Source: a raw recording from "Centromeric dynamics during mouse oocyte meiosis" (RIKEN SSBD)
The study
A collection of confocal time-lapses of mouse oocytes in meiosis, on SUMO, PIAS ligases, Sgo2 and PP2A at centromeres and on centromeric cohesion.

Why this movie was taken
It is one of several recordings comparing a dominant-negative PIAS tethered to kinetochores (CENP-C) through a Rec8 fragment that is, by its name, either cleavable or non-cleavable. Rec8 is a meiotic cohesin subunit that separase can cut. This oocyte has the non-cleavable form, mNeonGreen-PIAS(dn)-Rec8f(nc)-CENP-C. Left panel: green, the fusion; magenta, H2B-mCherry (chromosomes); maximum projection of 10 planes 2.6 µm apart, so depth is lost. Right panel: transmitted light, middle plane only. 147 frames, about 6.02 min apart, 0 to 879 min; 0.119 µm per pixel, 30 µm field. The meiotic stage at the first frame is not recorded. Whole-field jumps are probably microscope re-centring. Images are smoothed, gamma 0.8, with one fixed contrast per channel, so a weak channel can be mostly background; bleaching is uncorrected. One frame is missing and black. The file was not selected for what it shows and may be uneventful.
Question the movie was meant to answer (inferred from the record): where is the tethered fusion over time, and how do the chromosomes behave in an oocyte expressing it?

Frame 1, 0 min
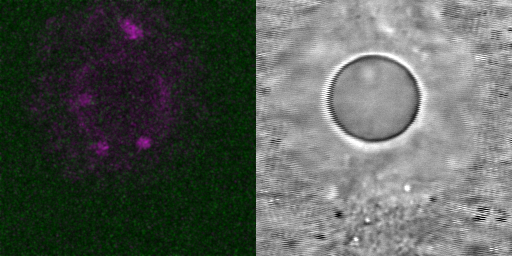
This is a fully grown mouse oocyte still in prophase I arrest, with its nucleus, the germinal vesicle, intact. The transmitted-light panel shows one smooth, refractile nucleolus about 10–11 µm across. H2B-mCherry fills a faint nuclear area roughly 21 µm wide, marks a partial rim around the nucleolus and concentrates in a few clumps, two of them beside its lower edge. These are probably clustered pericentromeric heterochromatin. No condensed bivalents are visible.

When meiosis resumes, CDK1 activity normally dismantles the nucleolus and envelope, the chromosomes condense, and a spindle assembles without centrosomes and aligns the bivalents. At anaphase I separase cuts Rec8 along chromosome arms, releasing homologues, while Sgo2–PP2A keeps centromeric Rec8 dephosphorylated and uncut, so sister chromatids stay together until meiosis II.

PIAS proteins are SUMO ligases. Here a dominant-negative PIAS is carried to kinetochores by CENP-C, and the Rec8 linker should resist separase, so the inhibitor should remain there through anaphase I. The test is whether blocking SUMO ligation at that site disturbs alignment, cohesion or segregation.

The mNeonGreen fusion forms no centromeric foci above background yet. It may be scarce, perhaps because expression has only begun, or not yet concentrated at centromeres; this frame cannot distinguish these.

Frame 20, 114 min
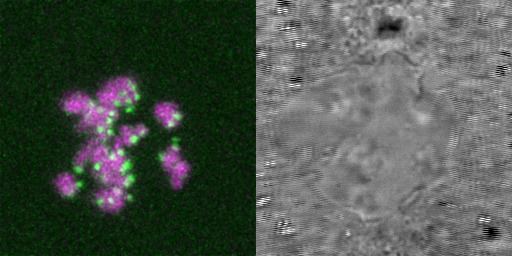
The oocyte has resumed meiosis. Its nucleolus is still sharp at 72 min and gone at 78 min, which places germinal vesicle breakdown close to that 6-min step. Chromatin condensation starts earlier: from about 48 to 72 min H2B-mCherry brightens and gathers from a haze into irregular strands inside the still-visible germinal vesicle. At 78 min it forms a curved mass around an empty centre, and by now it has resolved into compact bodies, some standing apart, consistent with condensing bivalents in early prometaphase. CDK1 probably drives all these changes. Wrinkled edges around the organelle-poor zone may be envelope remnants.

The mNeonGreen fusion now forms bright paired or single foci on the chromosomes, as expected for CENP-C-directed kinetochore loading. They are absent at 78 min, faint at 84 min and clear by 90–96 min, so they appear within about 6–12 min of nucleolar loss. Such close timing suggests that breakdown admits a dilute cytoplasmic pool or makes kinetochores able to bind it, although protein reaching a visible level only now is not excluded. Many foci lie along the inward-facing chromatin edge, perhaps where chromosomes meet a forming, unlabelled spindle. Alignment has not yet occurred, so the inhibitor's effect cannot be judged.

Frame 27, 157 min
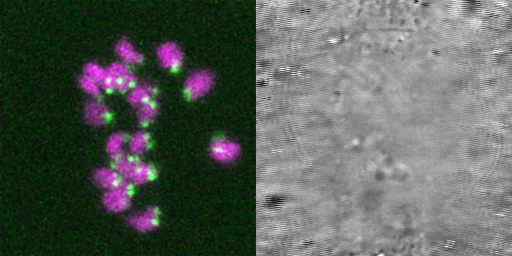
The oocyte is moving its bivalents apart in early prometaphase, before any alignment. The large H2B-mCherry mass resolves into about 16 rounded bodies (20 bivalents expected, some overlapping), and compaction appears to continue. The chromosome set lengthens from about 16 to 23 µm. Spreading accelerates late, as another bivalent clearly leaves the main group between 151 and 157 min.

Fusion foci stay at chromosome edges, and many face the chromosome-poor centre, including those on the outlying bivalents. In normal mouse oocytes, growing microtubules push chromosomes outward while kinetochores face the microtubule mass. That probably explains this arrangement, though the spindle is unlabelled. Foci often sit on one side rather than at opposite ends, suggesting most bivalents are not yet bi-oriented; this is normal so early and says nothing about the inhibitor.

The wrinkled edge of the organelle-poor zone is pushed smooth and round by 120–132 min and swells from about 21 to 24 µm by 144 min, in step with the spreading chromosomes, then fades by 157 min. An expanding microtubule mass pressing on residual envelope or other membranes would explain this, although the edge may be only excluded organelles.

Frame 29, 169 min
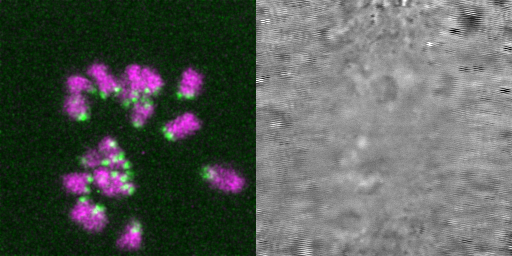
The oocyte is turning its bivalents into a radial arrangement, kinetochores inward and arms outward. The lowest bivalent's fusion foci swing from its lateral side to its inward end. The far outlier, compact at 157 min, lies by 163 min as an elongated body (about 4 to 5.5 µm) with its foci leading inward, through stretching or a change of tilt in projection. In normal mouse oocytes, kinetochores engage a central microtubule mass while chromokinesins push arms outward; that probably produces this pattern.

The set is now rounder: its length holds at about 22–23 µm while its width grows from about 19 to 22 µm, so lengthwise expansion has paused. A gap of a few micrometres opens between the two main groups.

Several separated bivalents carry both visible foci at the same end, so their homologues apparently face one way and are not bi-oriented. This still fits normal early prometaphase. The fusion remains kinetochore-bound, and its inhibitor effect cannot yet be judged.

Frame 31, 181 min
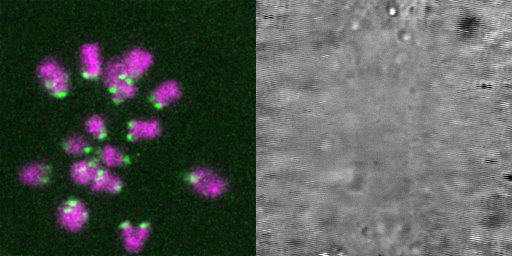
The oocyte is still pushing its bivalents outward, and the pause in lengthwise spread has ended: the chromosome set grows from about 22 to 24–25 µm in both directions. The compact lower group loosens into distinguishable bivalents, and one at its outer edge moves clear by a few micrometres. Fusion foci on most peripheral bivalents still point inward, consistent with chromokinesins pushing arms away from an expanding, unlabelled microtubule mass while kinetochores stay engaged with it.

Some homologous centromeres are now spreading apart. The bivalent at the mid-right flank widens its two foci steadily from about 1 to 1.5 µm, and the lowest becomes V-shaped, with foci about 2.3 µm apart at its tips. Kinetochore–microtubule forces may be splaying homologues still joined by chiasmata, although rotation in projection could contribute. Two central bivalents show foci on roughly opposite sides, making them candidates for early bi-orientation. Most bivalents are not bi-oriented and no plate has formed, so the inhibitor's effect remains unjudged.

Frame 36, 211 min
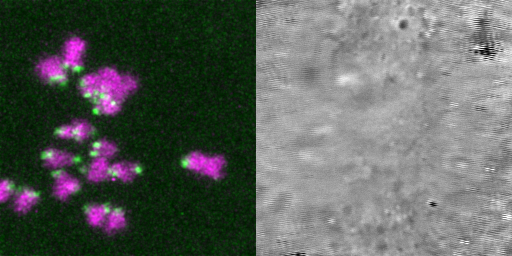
The oocyte is beginning to bi-orient some bivalents. Near the centre, two stretch along roughly parallel axes with fusion foci at opposite ends, about 2.5–3.5 µm apart; one of them clearly shows this by 199–205 min. A third candidate may be two overlapping bodies. Opposing microtubule pulls probably create this arrangement, implying a spindle axis roughly in line with the far outlier, though the spindle is unlabelled.

The ring is also becoming asymmetric: bivalents on its flank facing the outlier move in toward the others, leaving a loose band plus outliers. One drops into the central group by 211 min with both foci still facing one way, so movement toward the middle precedes its bi-orientation. The upper cluster, its neighbours and the outlier remain mostly one-sided.

The V-shaped bivalent's foci close together by 187 min, so its splaying was transient or partly rotation. No plate exists yet, and this mixture still fits normal prometaphase despite kinetochore-bound inhibitor.

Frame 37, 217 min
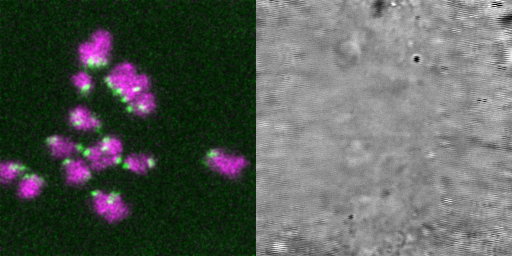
The oocyte is adding to its bi-oriented bivalents without yet congressing them. The third central candidate, uncertain at 211 min, now shows fusion foci at opposite ends, about 4 µm apart. It and its two neighbours form a tandem row along nearly one axis, each probably under opposing microtubule pulls, with foci of adjacent bivalents only about 1 µm apart. In a metaphase plate they would lie side by side, so bi-orientation is running ahead of alignment here. The bivalent that recently joined this group still carries both foci on one side.

The upper cluster elongates and its foci line up along its inward edge, suggesting its kinetochores are engaging the unlabelled spindle laterally or from one pole. A small bivalent now stands alone beside it, though projection hides its origin. The far outlier holds its distance from the row to within about 1 µm, foci inward, which suggests it is held or carried with the spindle on one side rather than making progress toward the middle. Such stragglers still fit normal prometaphase, so the inhibitor's effect stays unjudged.

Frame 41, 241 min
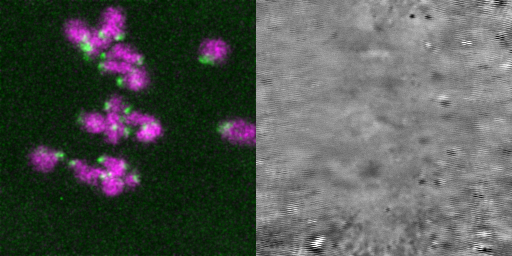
The oocyte is starting to congress its bivalents. The tandem row shortens steadily from about 13–14 µm at 223 min to about 10 µm, becoming a compact central group, so bi-orientation is now being followed by alignment. In the upper cluster, a slender bivalent shows fusion foci at both ends, about 3.5–4 µm apart, by 235 min, then lies among roughly parallel neighbours. Balanced opposing pulls are probably stacking these bivalents side by side along the same inferred spindle axis. The upper, central and lower groups now form a broken band, not yet a plate.

Other bivalents are still misplaced. One beside the upper cluster moves about 5–6 µm away from the band between 223 and 241 min, toward the far outlier's side, while its former neighbour rejoins the cluster. Both outliers keep their foci facing the band on one side, suggesting attachment mainly to one pole. Another straggler remains on the opposite flank. The fusion stays kinetochore-bound, but incomplete alignment this early cannot be attributed to it.

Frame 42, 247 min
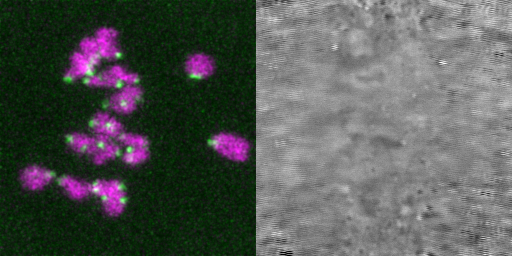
The oocyte is joining its bivalents into a more continuous band, though not yet a plate. Allowing for a whole-field shift of about 2 µm, the lowest bivalent of the upper cluster comes to lie almost against the central group, nearly closing the gap between them. The upper cluster's splayed lateral arm folds in toward its neighbour. In the lower group, a small protruding bivalent is drawn in, and fusion foci now appear on both sides, in two roughly parallel pairs about 2–3 µm apart. These may be two bi-oriented bivalents, though overlap makes the pairing uncertain. Opposing kinetochore pulls probably drive this local gathering.

Congression is uneven: the band stays about 22 µm long, and the central group still has bivalents partly end to end. Both outliers and the opposite-flank straggler remain off the band, with their foci on one side. The upper outlier shifts less than 1 µm bandward, too little to call a recovery. The fusion remains on kinetochores, and its inhibitory effect is still unjudged.

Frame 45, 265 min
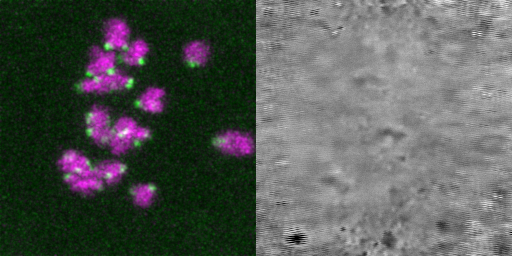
The oocyte is exchanging bivalents between band and periphery rather than steadily building a plate. The opposite-flank straggler closes in by 253 min and lies within the lower group by 259 min, a genuine recovery. Losses offset it: the bivalent that had bridged the upper and central groups moves toward the outliers' side, with its fusion foci gathered at the band-facing end by 259 min. That gap reopens, so the joining reported at 247 min was transient. A bivalent at the lower group's edge also separates between 259 and 265 min, weakening the earlier reading of two bi-oriented pairs there.

Attachments are probably being released and remade as Aurora kinases destabilise low-tension ones, as in normal oocytes, but microtubules are unlabelled. In the upper cluster, a slender bivalent apparently spans about 6 µm between opposite-end foci, suggesting strong opposing pulls, unless two overlap. The band remains about 22 µm long, and both outliers still face it one-sidedly. About three hours after nuclear breakdown, this instability cannot yet be blamed on the inhibitor.

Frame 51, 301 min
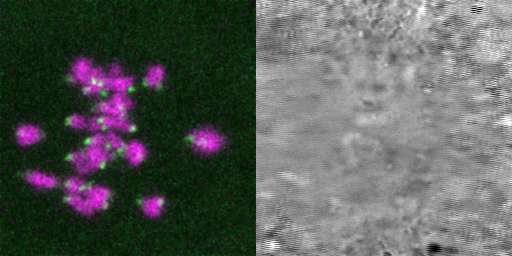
The oocyte is consolidating its band while still ejecting bivalents, so alignment gains are partly cancelled. The bivalent that had left the upper–central gap reaches one end of the slender bivalent by 277 min and is absorbed into the band by 295–301 min. The upper outlier comes within about 1–1.5 µm of the band by 283 min, then stalls. The groups merge into a nearly continuous column, shortening from about 21 to 19 µm.

Meanwhile, a bivalent emerges from the central group on the opposite flank at 271 min, reaches about 8 µm away by 283–295 min and stops, its fusion foci facing the band. A slender lower-group bivalent extends toward that side and stands nearly apart by 301 min. Misplaced bivalents on both flanks suggest unbalanced attachments on a bipolar but unlabelled spindle.

The presumed 6 µm bivalent now shows three foci and a small end body: probably two bivalents in tandem, though overstretching or homologue separation is possible. The far outlier is essentially unchanged. Nearly four hours after breakdown, the inhibitor still cannot be blamed.

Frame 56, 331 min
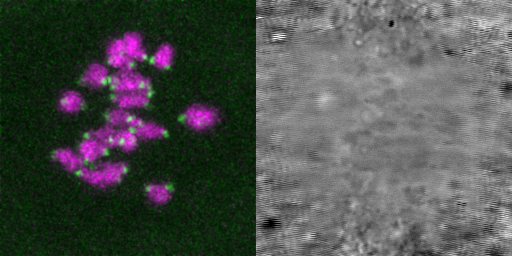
The oocyte is improving its band locally, still without forming a plate. In the upper half, two bivalents lie stacked in parallel by 325 min and remain so, with fusion foci at opposite ends about 4–4.5 µm apart. They are probably bi-oriented under tension. The band stays about 19 µm long, and its upper half leans toward the outliers' side.

Edge attachments keep turning over. A bivalent swings away from the central group by 313 min, then is back against it by 325 min. The slender lower bivalent repeatedly detaches and rejoins, and another, its origin unclear, stands off the upper band at 331 min with paired foci facing inward.

The opposite-flank straggler, stationary until 313 min, comes closer, while its projected distance to the far outlier falls from about 21 to 19, then abruptly to 15 µm. Spindle tilt in depth could explain much of that last jump, but the stacked bivalents do not foreshorten, so some recovery is possible. About four hours after breakdown, this still cannot be blamed on the kinetochore-bound inhibitor.

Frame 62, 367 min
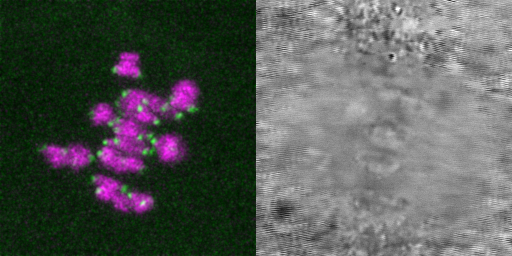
The oocyte is recovering its most distant bivalents while others peel off the band, so individual chromosomes improve but a plate still does not form. The bivalent beyond the lower group closes in from about 7 to 3 µm between 331 and 343 min, then merges with it. The mid-flank outlier and opposite-flank straggler converge from about 15 to 9 µm and end almost against the band. Central bivalents keep their width, so tilt alone is unlikely to explain this; conversion to bipolar attachment is probable, though overlap hides it.

Meanwhile, the top bivalent separates along the band's axis, with fusion foci on both flanks: probably bi-oriented but not packed with the rest. Another bivalent leaves the upper band and overlaps the one already standing off there. At the lower flank, a detached body lengthens from about 4 to 6 µm by 367 min, probably a second bivalent joining in tandem, though stretching is possible.

About five hours after breakdown, alignment looks slow, but without a control it cannot be blamed on the kinetochore-bound inhibitor.

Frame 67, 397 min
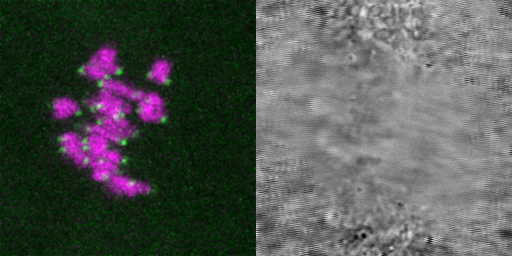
The oocyte is still gathering its bivalents into a narrower band, but it has not formed a plate. The chromosome set shrinks across the band from about 19 to 14 µm, while its length changes only from about 19 to 18 µm. Most of this comes from two recoveries: the lower-flank tandem pair reaches the band by 373 min, and the mid-flank outlier enters it by 379 min. In the lower half, several slender bivalents lie roughly parallel at 379–385 min, some with fusion foci at opposite ends, then pack into a curved column. Opposing pulls probably act on these, though spindle rotation may add to the narrowing.

Other attachments remain unstable. The overlapping upper bivalents separate, leaving one about 2 µm off the band. Another upper-band body joins the top bivalent outside the band. The small bivalent on the opposite flank drifts out, in and out again, its focus facing the band, suggesting unbalanced attachment.

The fusion stays at kinetochores, and no homologue segregation is visible about 5.5 hours after breakdown.

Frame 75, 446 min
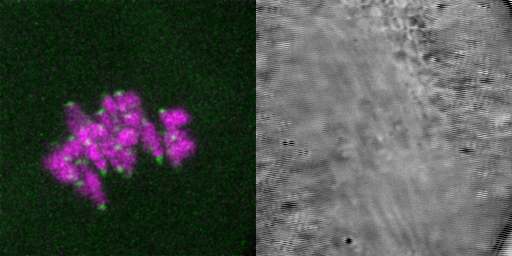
The oocyte is turning its spindle as a unit while packing more bivalents into the band. Bivalent axes swing together by roughly 50° and the band tilts with them, most clearly between 427 and 446 min. Fine striations in the transmitted-light panel, probably microtubule bundles, turn to nearly the same direction, supporting the spindle axis inferred earlier from the fusion foci. Actin or cytoplasmic forces could drive this, although passive rolling of the oocyte is possible. What may be the cell margin also enters the field, but re-centring prevents calling this spindle migration.

The opposite-flank bivalent rejoins the band by 403–415 min. Slender bivalents then lie in parallel, several with foci at opposite ends, consistent with tension. The separate top bivalent meets the band by 446 min, though overlap could mimic this. Two bodies at the band's other end remain arranged along the spindle axis, so the plate is still imperfect.

About six hours after breakdown, the fusion stays on kinetochores and homologues have not segregated.

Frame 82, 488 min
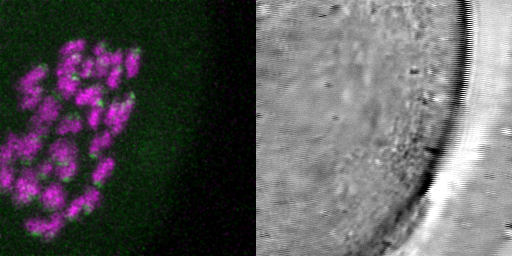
The oocyte has probably just entered anaphase I, with homologues coming apart. Its plate-like band loosens from 470 to 482 min, so the earlier packing did not last. Then, between 482 and 488 min, about 15–18 bulky bodies become roughly 30 smaller ones, and the set lengthens from about 16 to 24 µm, mainly along the spindle axis. Separase cutting arm Rec8 would release chiasmata this abruptly. Simple loosening would not easily explain smaller, more numerous bodies, although overlap prevents counting 40 dyads or excluding separated sisters.

Segregation is already polarised: in both halves of the set most fusion foci sit at the poleward end of their chromosome, so centromeres lead and arms trail, as kinetochore pulling would produce. Bodies still occupy the whole axis without a clear midzone gap, as expected this early; incomplete alignment may add to the spread. About seven hours after breakdown, this timing is not obviously delayed, and the inhibitor's role remains unproven.

Fusion foci persist on many bodies, fitting the non-cleavable linker. They are weaker than in prometaphase, but they faded gradually over the preceding hours, so bleaching or turnover is likelier than a cut at anaphase. Beforehand, the spindle striations turn another 50° or so; the nearby cortex confirms a peripheral spindle, but not active migration.

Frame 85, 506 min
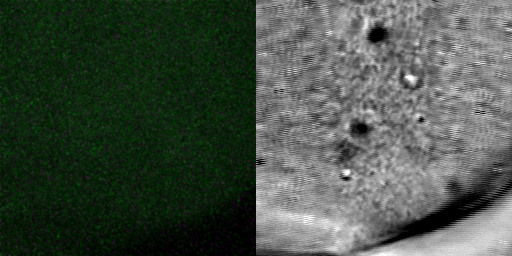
The oocyte completes a clear homologue separation and begins dividing its cytoplasm, consistent with first polar body formation. Between 488 and 494 min, the spread chromosomes sort into two groups, their visible centres about 16 µm apart. Spindle elongation and kinetochore pulling probably drive this rapid separation. Opposite the chromosome-free gap, the cortex indents and the cytoplasmic background narrows, as expected when signals from the anaphase spindle direct an actomyosin furrow there.

One or two slender chromosomes trail toward the gap, but no bridge is visible; the cropped edge could hide others. Fusion foci persist in both groups at 494 min and in the one still visible at 500 min. The kinetochore-bound inhibitor therefore did not block gross anaphase I, although correct partitioning and sister cohesion remain unresolved.

By 506 min all chromosomes lie outside the imaged volume, so this is lost tracking, not loss of chromatin or fusion; completion of polar body extrusion cannot be judged.

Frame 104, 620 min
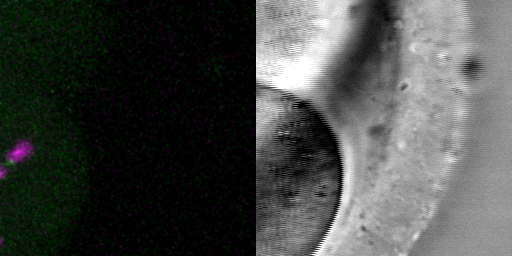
The oocyte has probably extruded its first polar body, so the furrow seen at 494–500 min appears to have led to cytokinesis. From 506 to 578 min the imaged volume holds only chromosome-free cytoplasm with its margin and the zona pellucida, and most of the division is missed. A cleft and a boundary across the cytoplasm come into view by 584 min, and by 620 min a rounded body with its own sharp margin lies beside a second cytoplasmic mass. Its curvature suggests a diameter of about 20–27 µm, plausible for a mouse polar body or somewhat large; since neither mass is seen whole, which daughter is the polar body is inferred, and abscission cannot be seen.

Chromosomes marked by H2B-mCherry reappear at 602 min, inside this body. By 608–620 min three are visible, still condensed, two close together and one several micrometres away. At 602 min one carries two fusion foci at the same end, about 0.8 µm apart, which would fit the paired sister kinetochores of an intact dyad, although overlapping chromosomes are possible. Foci remain to 620 min, more than two hours after anaphase onset, as an uncut linker would allow. The oocyte's own chromosomes remain out of view, so its sister cohesion and the partitioning are still unresolved.

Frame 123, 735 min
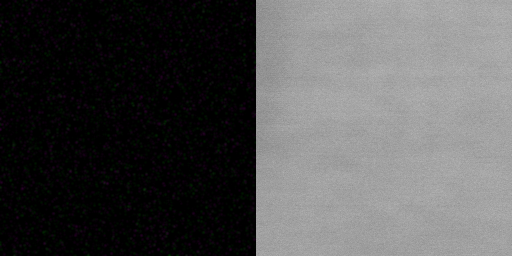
The oocyte's chromosomes cannot be followed through this interval, because the whole oocyte leaves the imaged volume. The polar body and zona pellucida shift together by about 5–6 µm between 620 and 638 min, and the zona then continues at a similar pace until only medium remains by 735 min. This steady, shared displacement, with a defocusing particle carried along on the zona, indicates stage or tracking drift or passive rolling rather than cell migration.

The polar body still has a smooth, rounded margin at 638 min, with no fragmentation visible, which supports extrusion but does not prove abscission. Its H2B-mCherry chromosomes and weak fusion focus are already outside the field by then, so their absence reports neither chromatin loss nor linker cleavage.

Normal mouse oocytes now form a second spindle and arrest in metaphase II, with centromeric Rec8 holding sisters together. Whether this oocyte does so with the inhibitor still tethered remains unanswered.

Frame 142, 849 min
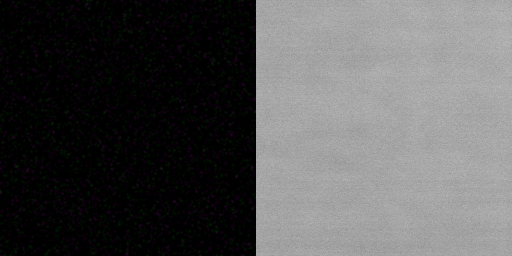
The oocyte and its polar body stay outside the imaged volume from 735 to 849 min, so this interval reports nothing about their meiotic state. Transmitted light shows only featureless medium, and neither H2B-mCherry nor the fusion rises above scattered noise. Isolated specks do not persist between frames and have no chromatin beside them, so they are not kinetochores. Absence here is lost tracking, not cell death, chromatin decondensation or linker cleavage.

By now, roughly six hours after anaphase onset, a normal mouse oocyte would probably be arrested in metaphase II, its sister chromatids held together by centromeric Rec8 that Sgo2–PP2A protected during anaphase I. Premature sister separation, if kinetochore-bound PIAS(dn) weakened that protection, would most readily show at this stage, but it cannot be tested here. The last direct evidence remains the weak fusion focus beside condensed polar-body chromosomes at 620 min.

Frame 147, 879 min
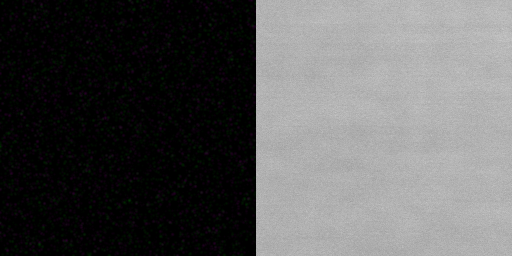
The oocyte and its polar body remain outside the imaged volume to the end of the recording, so its final meiotic state is unknown. Neither H2B-mCherry nor the fusion rises above scattered noise, and the slight brightening of transmitted light across bare medium reflects illumination rather than cells.

What the movie does establish ends earlier. The fusion loaded onto kinetochores shortly after nuclear breakdown and was still there on separated chromosomes at 494–500 min, with a weak focus beside polar-body chromatin at 620 min, as expected if separase cannot cut the linker. With it in place, bivalents bi-oriented, congressed slowly and imperfectly, then separated and probably yielded a polar body. PIAS(dn) at kinetochores therefore did not prevent anaphase I in this oocyte. Whether it caused the unstable alignment, or weakened the centromeric cohesion that should hold sisters until meiosis II, would need control oocytes and a view of metaphase II chromosomes.

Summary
Meiosis I depends on CDK1 to start division, kinetochore–microtubule pulls to bi-orient bivalents, and separase to cut arm Rec8 so that homologues part. This oocyte began in prophase arrest with its nucleolus intact, condensed its chromatin from about 48 min, and lost the nucleolus between 72 and 78 min. Fusion foci appeared at kinetochores from 84 to 96 min. Bivalents spread outward until about 181 min with many kinetochores facing inward, probably around a growing microtubule mass. By 199–217 min some central bivalents carried foci at opposite ends, so they were probably bi-oriented. From 241 to 446 min bivalents gathered into a narrowing band, while individuals repeatedly left and rejoined it. Late in this period the band and spindle striations turned together.

At 482–488 min the bulky bodies became about 30 smaller ones, most with foci at their poleward ends, consistent with anaphase I onset. Two separated groups were visible at 494 min, with the cortex furrowing between them. A probable polar body held condensed chromosomes at 602–620 min. The oocyte's own chromosomes were out of view from 506 min.

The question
The movie answers this partly. Fusion location is clear through meiosis I: no foci at 0–78 min, kinetochore foci from 84–96 min, slow fading from about 200 min, persistence on separating chromosomes at 488–500 min, and foci on polar-body chromosomes at 602–620 min. This fits an uncleavable linker but does not prove it. In two recordings of the cleavable form, foci dwindled after anaphase in one oocyte and remained visible in the other, so persistence in one oocyte is weak evidence.

Chromosome behaviour is also visible. Bivalents bi-oriented and congressed unevenly (211–446 min), and homologues then separated (488–494 min), so the tethered PIAS(dn) did not block anaphase I. Breakdown to anaphase took about 6.8 h, close to the 7–8 h in two cleavable-form oocytes and another non-cleavable one, and one cleavable-form oocyte also had misaligned bivalents late. The uneven alignment is therefore not special to the non-cleavable linker; whether PIAS(dn) contributes needs oocytes without it. Sister cohesion in meiosis II, perhaps the key test, was not recorded.

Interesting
1. Bivalents kept leaving and rejoining the band (241–415 min), and the band loosened at 470–482 min, just before anaphase. Attachments may be unusually unstable, or the checkpoint may tolerate imperfect alignment, as it does a few misaligned bivalents in mouse oocytes [PMC3898714]. The exchange is fairly certain; its cause is not. Compare oocytes without PIAS(dn) and with catalytically active PIAS, using labelled microtubules, a Mad2 reporter and Aurora inhibition.

2. Band and striations turned together by about 50° (mainly 427–446 min), then striations turned another 50° or so before anaphase. This could be active spindle orientation or whole-oocyte rolling. I am confident of the turning, but not of its source. Track spindle, cortex and zona together in a wider field, with and without actin inhibition.

3. Fusion foci appeared within about 6–12 min of nucleolar loss, and three other oocytes that broke down at different times kept the same close order. Kinetochore loading therefore probably follows breakdown, through nuclear entry or a CENP-C change in M phase, rather than slow protein accumulation. The timing is clear; the mechanism is a guess. Hold oocytes in prophase with milrinone after injection and see whether foci form.

